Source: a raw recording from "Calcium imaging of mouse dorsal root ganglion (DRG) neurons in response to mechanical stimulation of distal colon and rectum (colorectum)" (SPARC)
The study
The authors record mouse dorsal root ganglion (DRG) neurons while applying mechanical stimuli (distension, mucosal shear) and then chemical stimuli to the attached colorectum, to characterise colorectal afferents and map them across ganglia.

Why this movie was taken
It is one of many recordings made to survey responses ganglion by ganglion. It shows the T12 DRG of a male mouse (9.4 weeks, saline group), live ex vivo and still connected to the colorectum. VGLUT2 sensory neurons express GCaMP6f (brighter when calcium rises); only a small share serve the colon. The stimulus, read from the file name, is fluid flow along the colorectal lining; its onset is not recorded. Widefield. Top: fluorescence, reduced in size. Bottom: the same field aligned, showing each spot's rise over baseline relative to its surroundings (black none, white 4%), lightly smoothed in space and time; it hides field-wide changes, and movement, focus shifts, debris or dust can light it up. 175 frames, 0 to 34.8 s, one kept in 20 of 3500, so brief events can be missed. Scale not recorded; the record's pixel size and frame rate do not fit this file.

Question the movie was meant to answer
Does any neuron in this ganglion change its calcium signal during mucosal shear, and if so, where and when?

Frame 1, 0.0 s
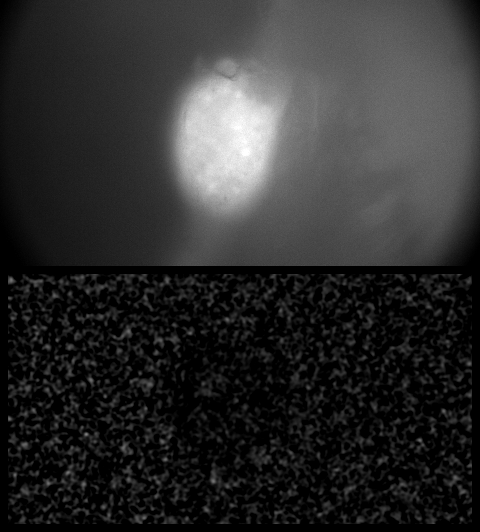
The T12 dorsal root ganglion packs together the cell bodies of sensory neurons, each with one axon branch running to a peripheral target and another to the spinal cord. Most serve skin, muscle or other viscera; the few that supply the colorectum, probably through the splanchnic pathway at this level, are the ones this stimulus could recruit. Flow along the lining should deform their endings, open mechanically gated channels and start action potentials. When spikes reach or invade the soma, voltage-gated calcium channels open, and GCaMP6f in the VGLUT2 neurons brightens within a fraction of a second, then fades more slowly as calcium is pumped out and buffered. A responder should therefore be a single soma-sized spot rising in place, perhaps repeatedly.

At this moment the ganglion appears quiet. The oval body glows far above the surrounding tissue and nerve root, with densely crowded somata and a few brighter spots, but steady brightness reflects indicator amount, resting calcium, depth and autofluorescence, not firing. The rise-over-baseline map shows only faint speckle, no stronger inside the ganglion than outside it, so no neuron stands out as active. Whether flow has begun is unknown, so this is a reference state rather than proof of an unstimulated one.

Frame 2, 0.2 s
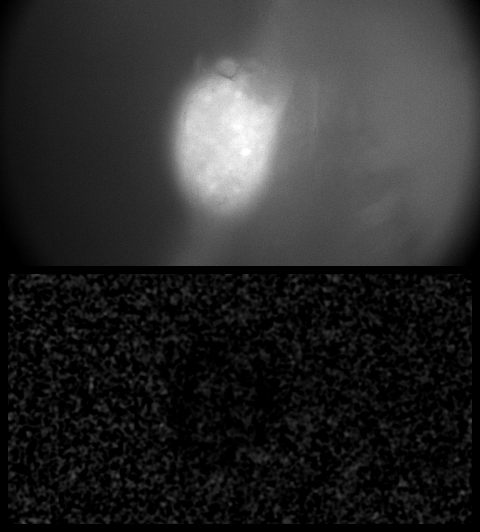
The ganglion stays quiet over this fifth of a second: no soma-sized spot rises within it, and the brighter cell bodies look the same as before. GCaMP6f needs only tens to a few hundred milliseconds to report a burst of spikes, so a strongly recruited neuron could already have begun to brighten, but none has. The faint speckle in the rise map rearranges and weakens slightly, inside and outside the ganglion alike, which marks it as camera and photon noise rather than calcium entry.

The speckle is weakest over the ganglion itself, probably because its bright somata give a steadier signal relative to noise, so a clear rise in a superficial neuron should stand out there. Sparse single spikes, or activity in deep cells diluted by out-of-focus glow, could still escape. Silence fits either flow not yet started or no colorectal afferent recruited so far.

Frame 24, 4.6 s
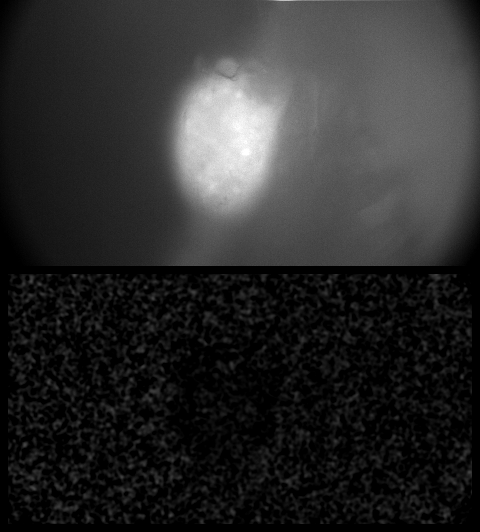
The ganglion still shows no sustained neuronal response: at 4.6 s its somata keep their steady brightness and the rise map over them is again weak, unstructured speckle. The one possible event is brief. Two faint, diffuse patches, each somewhat broader than a single soma, reach only about 1% on the ganglion rim toward the pole opposite the small rounded bleb. One peaks near 3.0 s and the other near 3.4 s, and both have sunk back by 4.6 s.

A rise and fall of about a second could fit small GCaMP6f transients in cells lying deep and out of focus, which would blur their outline. A local refocus of the rim is the rival explanation, because the two patches nearly overlap in time and a weaker glow at both sites was already present at 0.2 s. Sideways movement is unlikely, since the ganglion shifts by less than about 2% of a soma width. They remain unproven candidates; recurrence in place, without the other rim patch, would favour a real afferent.

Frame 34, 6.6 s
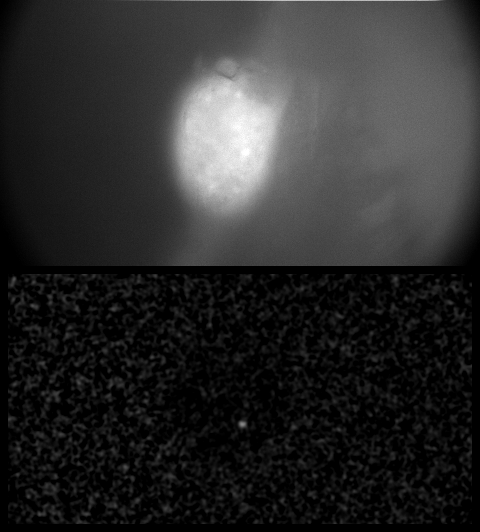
One neuron has probably begun to fire: a single compact, soma-sized spot inside the ganglion, touching its brightest cell body but centred beside it, rises in place while the surrounding somata stay quiet. It is absent at 5.6 s, then steps up at 6.0 s and again at 6.4 s, reaching about 2% in the smoothed map and about 3% in the unsmoothed fluorescence, and is still about 2% at 6.6 s. Two abrupt steps, with partial decay after each, look like separate spikes or tight clusters of spikes rather than one smooth build-up. GCaMP6f in DRG somata can follow single action potentials at up to about 4 per second [PMC6513768]. The true change in that cell is probably larger, because out-of-focus glow from neighbours dilutes it.

A shift or refocus should also light up other bright somata and the ganglion rim, and neither does; the brightest soma itself barely changes. Calcium entry is therefore the better explanation. The earlier rim patches have not returned, which weakens them as responders. With flow onset unknown, this could be a shear-sensitive colorectal afferent or spontaneous firing.

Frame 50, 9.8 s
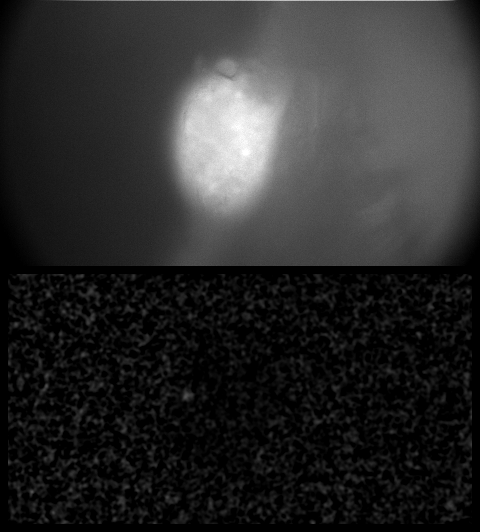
The neuron beside the brightest soma fires in separate events. Its signal steps up again at 7.0 and 7.4 s to a peak of roughly 4% (nearly 5% unsmoothed), decays to about 1% by 8.2-8.4 s, jumps by about 3% at 8.6 s in exactly the same place, then fades and is gone by 9.6-9.8 s. Each fall is close to exponential with a time constant of about half a second. This sawtooth of abrupt rises and smooth falls is the shape expected when single spikes or brief clusters each admit a pulse of calcium that the soma then clears. Edge movement would not produce it, and the tissue neither shifts nor loses focus measurably here.

A second, weaker patch emerges on the ganglion's flank opposite this cell at about 8.4 s, peaks near 2% at 9.2 s and persists at about 1.5% at 9.8 s. It is soma-sized and stands alone on a rim that does not move, so a superficial or slightly out-of-focus neuron firing weakly is the likelier reading, though its low contrast leaves it unproven. Neither cell is tied to shear without a known flow onset.

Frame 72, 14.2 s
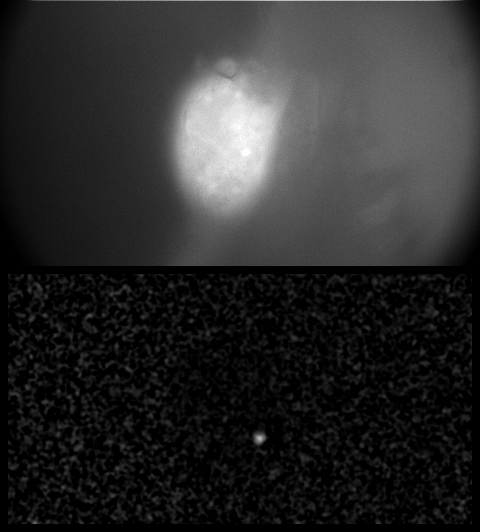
A second interior neuron has probably just begun to fire: a compact, soma-sized spot absent at 13.4 s starts to rise at about 13.8-14.0 s and stands about 3% above baseline at 14.2 s, with nothing comparable at the rim or in other bright somata. A rise within about 0.4 s fits spike-driven calcium entry, and its isolation argues against movement. It lies a little over two soma widths from both the brightest soma and the earlier active neuron, toward the pole opposite the bleb, so it is a different cell rather than the earlier one firing again. Its decay will help tell a single burst from continued firing.

The flank patch holds its place at about 1.5% until 11.2-11.4 s and is gone by 12.0 s. About three seconds in one soma-sized spot is plausible for prolonged low-rate firing, and the flank shows no shift that would mimic it, so it stays a weak neuronal candidate. At 12.4-12.8 s a faint, diffuse patch returns at one of the earlier rim sites, without its former partner; an out-of-focus cell or a local change in focus could produce it. Flow timing still cannot be assigned.

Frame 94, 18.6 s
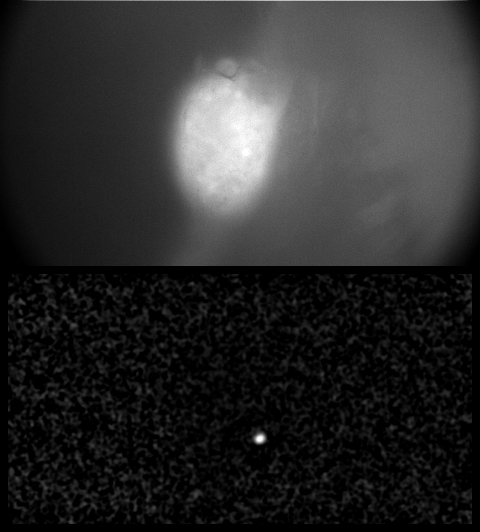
The neuron caught rising at 14.2 s now holds raised calcium for seconds, so 14.2 s was the start of a sustained response rather than a completed burst. Its soma reaches the top of the 4% scale by 14.6 s and stays there through 18.6 s, but the fluorescence itself shows what the ceiling hides: calcium climbs to a peak of about 6-7% near 15.6-16.0 s and then settles to roughly 5% by 17-18.6 s.

Continued spiking, with calcium entry roughly balancing extrusion, is the likeliest cause, and the early peak followed by a lower plateau would fit firing that slows after its onset. A single strong burst with slow clearance is possible in principle, but it should fade steadily instead of levelling off.

Neither position nor focus changes measurably over this interval, and the rim and other bright somata stay dark, so movement is a poor explanation. One persistent responder among silent neighbours fits sparse colorectal innervation and a slowly adapting afferent, but without the flow onset, spontaneous firing remains possible.

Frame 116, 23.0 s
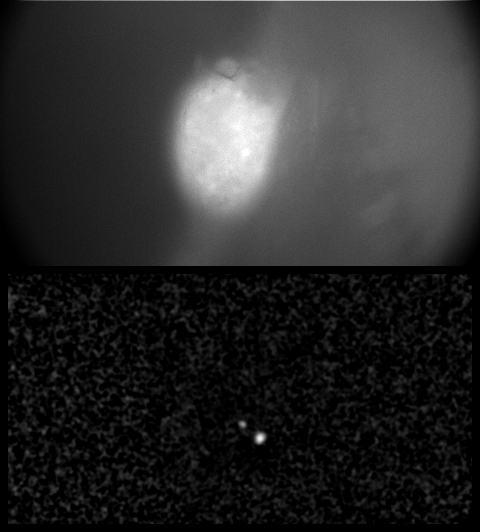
The neuron beside the brightest soma resumes firing while the sustained responder keeps its calcium raised. The returning spot coincides with the site active at 6.0-9.2 s, so this is almost certainly the same cell, not a newly recruited one. It is absent at 20.8 s, appears at 21.2-21.4 s, climbs to about 4% at 22.0-22.6 s and decays to about 2% by 23.0 s. The climb over several frames fits spikes arriving faster than the soma clears them, with a fresh jump at 22.6 s. No refocusing accompanies it, and the brightest soma itself does not light up.

The sustained neuron has now stayed elevated for nearly 9 s, but not evenly. From a plateau near 5% it dips to about 3.5-4% around 21.2-21.4 s, recovers to about 5.4% by 22.4-22.8 s and is near 4% at 23.0 s. Rebounds like this need new calcium entry, so continued, uneven spiking explains the response better than one burst with slow clearance. A sustained cell beside an intermittent one could mean slowly and rapidly adapting afferents, but without flow onset neither can be tied to shear.

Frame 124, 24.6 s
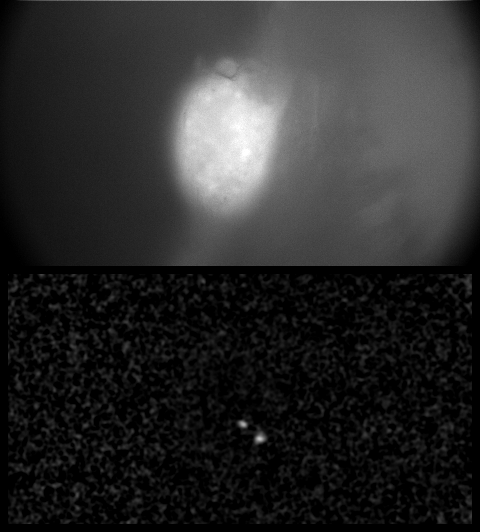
The neuron beside the brightest soma keeps firing in discrete events. Its signal falls after 23.0 s, jumps by about 3.5% at 23.4 s, decays to a faint spot by 24.2-24.4 s and jumps by about 3% again at 24.6 s. The rises are abrupt and the fall between them is smooth, with a time constant of about 0.6 s, close to the falls seen at 7.4-9.6 s. Single spikes or very brief clusters roughly a second apart, each cleared before the next, would produce this. Such fluctuations are well within what GCaMP6f can follow in a DRG soma [PMC6513768], and the tissue does not move at these moments, so edge movement is not needed to explain them.

The sustained neuron now declines more clearly, from about 4% at 23.0 s to just under 3% at 24.6 s, with a brief partial recovery at 24.2 s, after some ten seconds of raised calcium. Its firing has probably slowed, through adaptation or a weaker drive, so extrusion outpaces entry. The two time courses differ, which argues against one shared cause such as movement. Shear remains unproven as the trigger.

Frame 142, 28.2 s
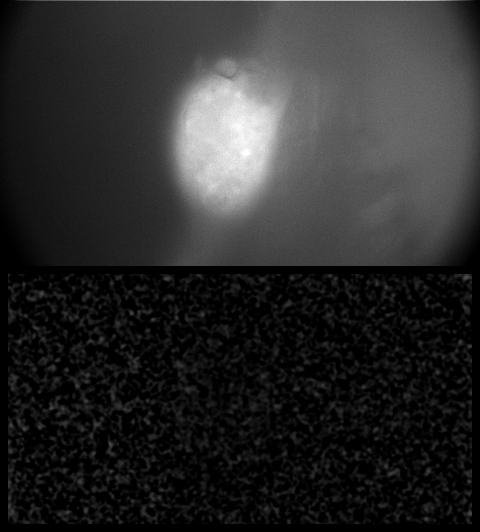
Both active neurons fall silent, and the ganglion returns to its resting state. The cell beside the brightest soma decays from its last event with a time constant of about half a second and is almost back to baseline by 25.2-25.4 s. The sustained responder drops from about 3% at 24.6 s to roughly 2% at 25.2 s and 1% at 25.8 s, is barely detectable at 26.4 s, and stays near baseline from 27.0 to 28.2 s.

This speed is informative. Once entry stops, the sustained cell clears its calcium in about two seconds, probably through membrane pumps with uptake into the ER and mitochondria. Its time constant of a little over a second is slower than its neighbour's, as expected after a heavier calcium load or if a few last spikes continue. A single burst could therefore hardly have held the signal up for ten seconds, which strengthens the case for continued spiking that ceased near 24.6 s.

The two cells end within about a second of each other, as they might if a shared drive such as flow stopped. However, the sustained cell was already falling before 24.6 s, so its ending is gradual, and coincidence or adaptation would also explain it. Focus does not change measurably, so it is an unlikely cause.

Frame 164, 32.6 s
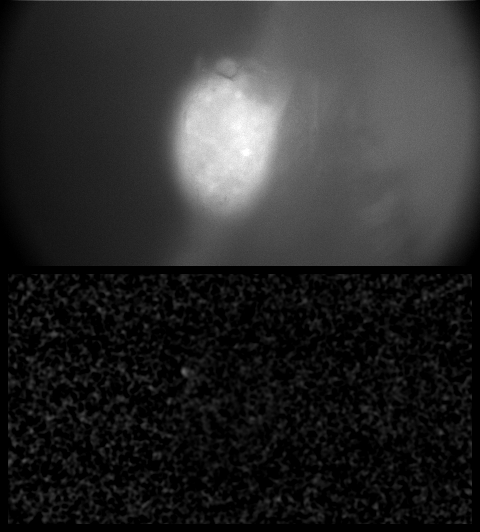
The two earlier responders stay silent, so their calcium has remained at rest since about 27 s, while a weak new candidate appears at the ganglion's edge, on the flank opposite the brightest soma. It lies two to three soma widths toward the bleb from the earlier flank patch, so it is a different source. A small, compact, soma-sized spot emerges from 28.6 s, reaches nearly 2% at 29.4-29.6 s, dips at 30.0-30.4 s, peaks near 2% at 31.2-31.4 s and persists at about 1.6% at 32.6 s. Holding one place for four seconds while rising and dipping, it exceeds the speckle and could be a superficial or partly out-of-focus neuron firing at a low, irregular rate.

The case is weaker than for the interior cells, because the spot lies on the bright rim. Yet that rim does not shift, focus stays the same, and no other part of this flank brightens with it, so calcium entry is the likelier cause. A broader, fainter patch brightens at 30.8-31.8 s, then goes, at the same rim site toward the pole opposite the bleb that glowed near 3.0 and 12.6 s; its diffuse form fits an out-of-focus source better than a cell in view. If flow did drive the earlier pair, this edge cell follows a different time course; spontaneous activity is equally possible.

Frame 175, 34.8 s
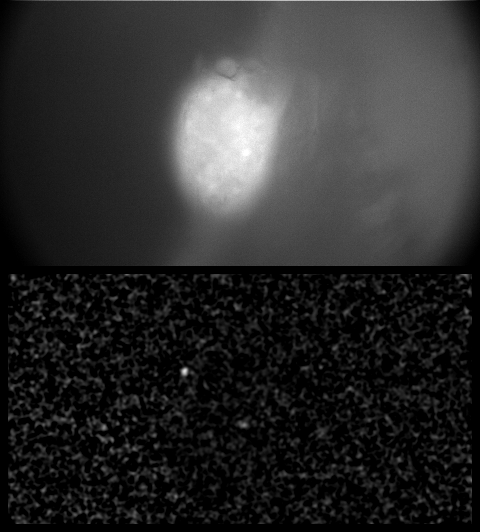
The edge candidate on the flank opposite the brightest soma now looks more like a real neuron with building calcium. Its compact, soma-sized spot stays in place, strengthening from under 2% at 32.6 s to about 2.5% by 34.0 s, dipping slightly at 34.4 s and ending at roughly 3.5%. Repeated spiking that keeps calcium entry ahead of extrusion would give this slow, uneven climb, now about six seconds long. The last step is less certain, because noise rises across the whole final map.

A faint streak along the adjoining rim comes and goes, but the rim itself does not shift and the somata do not change in focus, and the spot outlasts the streak. In the last frame a second spot appears at the site of the neuron beside the brightest soma. Its abrupt rise of nearly 3%, about as large as that cell's earlier steps, probably marks a fresh spike, though a single frame cannot show the decay that would confirm it.

Overall, two interior neurons probably changed calcium, one for more than ten seconds and one in repeated brief events, and the edge candidate was still rising when recording ended. Without flow onset, none can be assigned to mucosal shear.

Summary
The T12 ganglion holds sensory neuron somata that report firing when spikes open their calcium channels and GCaMP6f brightens; pumps and organelles then clear the calcium. Most somata stayed quiet. Neuron A, touching the brightest soma, fired in discrete events: steps at 6.0, 6.4, 7.0, 7.4 and 8.6 s, silence by 9.8 s, a second bout from 21.2-21.4 s with further steps at 22.6, 23.4 and 24.6 s, silence by 25.4 s, and probably one more spike in the final frame. Each step of 2-3.5% fell with a time constant usually near 0.5 s, as expected of single spikes or tight clusters; in a similar preparation GCaMP6f follows single spikes up to 4 per second [PMC6513768]. Neuron B, a separate cell just over two soma widths away, rose at 13.8-14.2 s, peaked at 6-7% near 15.6-16.0 s (above the map's ceiling), held about 5% with a dip near 21.4 s and a rebound, declined from 22.8 s and was dark by 27.0 s. Two weaker, soma-sized candidates lie on the opposite flank: D at 8.4-11.6 s (up to 2%), and C from 28.6 s to the end (up to 3.5%). Times assume 100 frames per second, the rate that group used before [PMC6513768], but the record does not confirm it.

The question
Partly answered. At least one neuron changes its calcium signal: B, compact and isolated, at 13.8-26.4 s (clearest at 15.0-18.6 s). A almost certainly does too, at 6.0-9.4 s, 21.2-25.2 s and probably 34.8 s, always in the same spot. C probably does and D possibly: both lie near the rim, but the ganglion drifts by less than about 2% of a soma width and its focus does not measurably change, so movement is a poor explanation. The diffuse rim patches at 3.0-3.8, 12.4-12.8 and 30.8-31.8 s are not convincing cells. The movie cannot show that shear caused any of this: flow onset is unknown, and it contains no repeated stimulus or no-flow control. Recordings of a T12 ganglion from the same mouse, probably during distension, also contain long, fluctuating rises, so a sustained rise is not specific to shear. In other work, mucosal afferents are rare in the splanchnic supply of the mouse colon (about 4% of mechanosensitive fibres), usually silent at rest, and answer stroking with brief bursts [PMC6288476]. Brief, deep or field-wide responses could have been missed.

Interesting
1. Neighbours A and B show different patterns, discrete spike-like events versus a sustained rise with an early peak. They could be afferents with different adaptation, or one could be spontaneously active. I am confident the patterns differ, unsure why. Repeated timed flow steps with no-flow intervals, plus axon recording, would test this.

2. A and B fall silent within about a second of each other, near 25-26 s. Flow ending, another shared input or coincidence could explain it; B was already declining, which weakens a sudden shared stop. Confidence is low from one event. Logging flow and repeating its offset would show whether the endings follow it; blocking colorectal nerve conduction would show whether they need colonic input.

3. A's steps look like countable spikes, whereas B's plateau does not resolve into any. B may fire faster than GCaMP6f can separate, or clear calcium more slowly (its final fall takes a little over a second, against half a second in A). Confidence is moderate for A and low for B. Full-rate traces with a verified clock and simultaneous soma recording would separate firing rate from clearance.

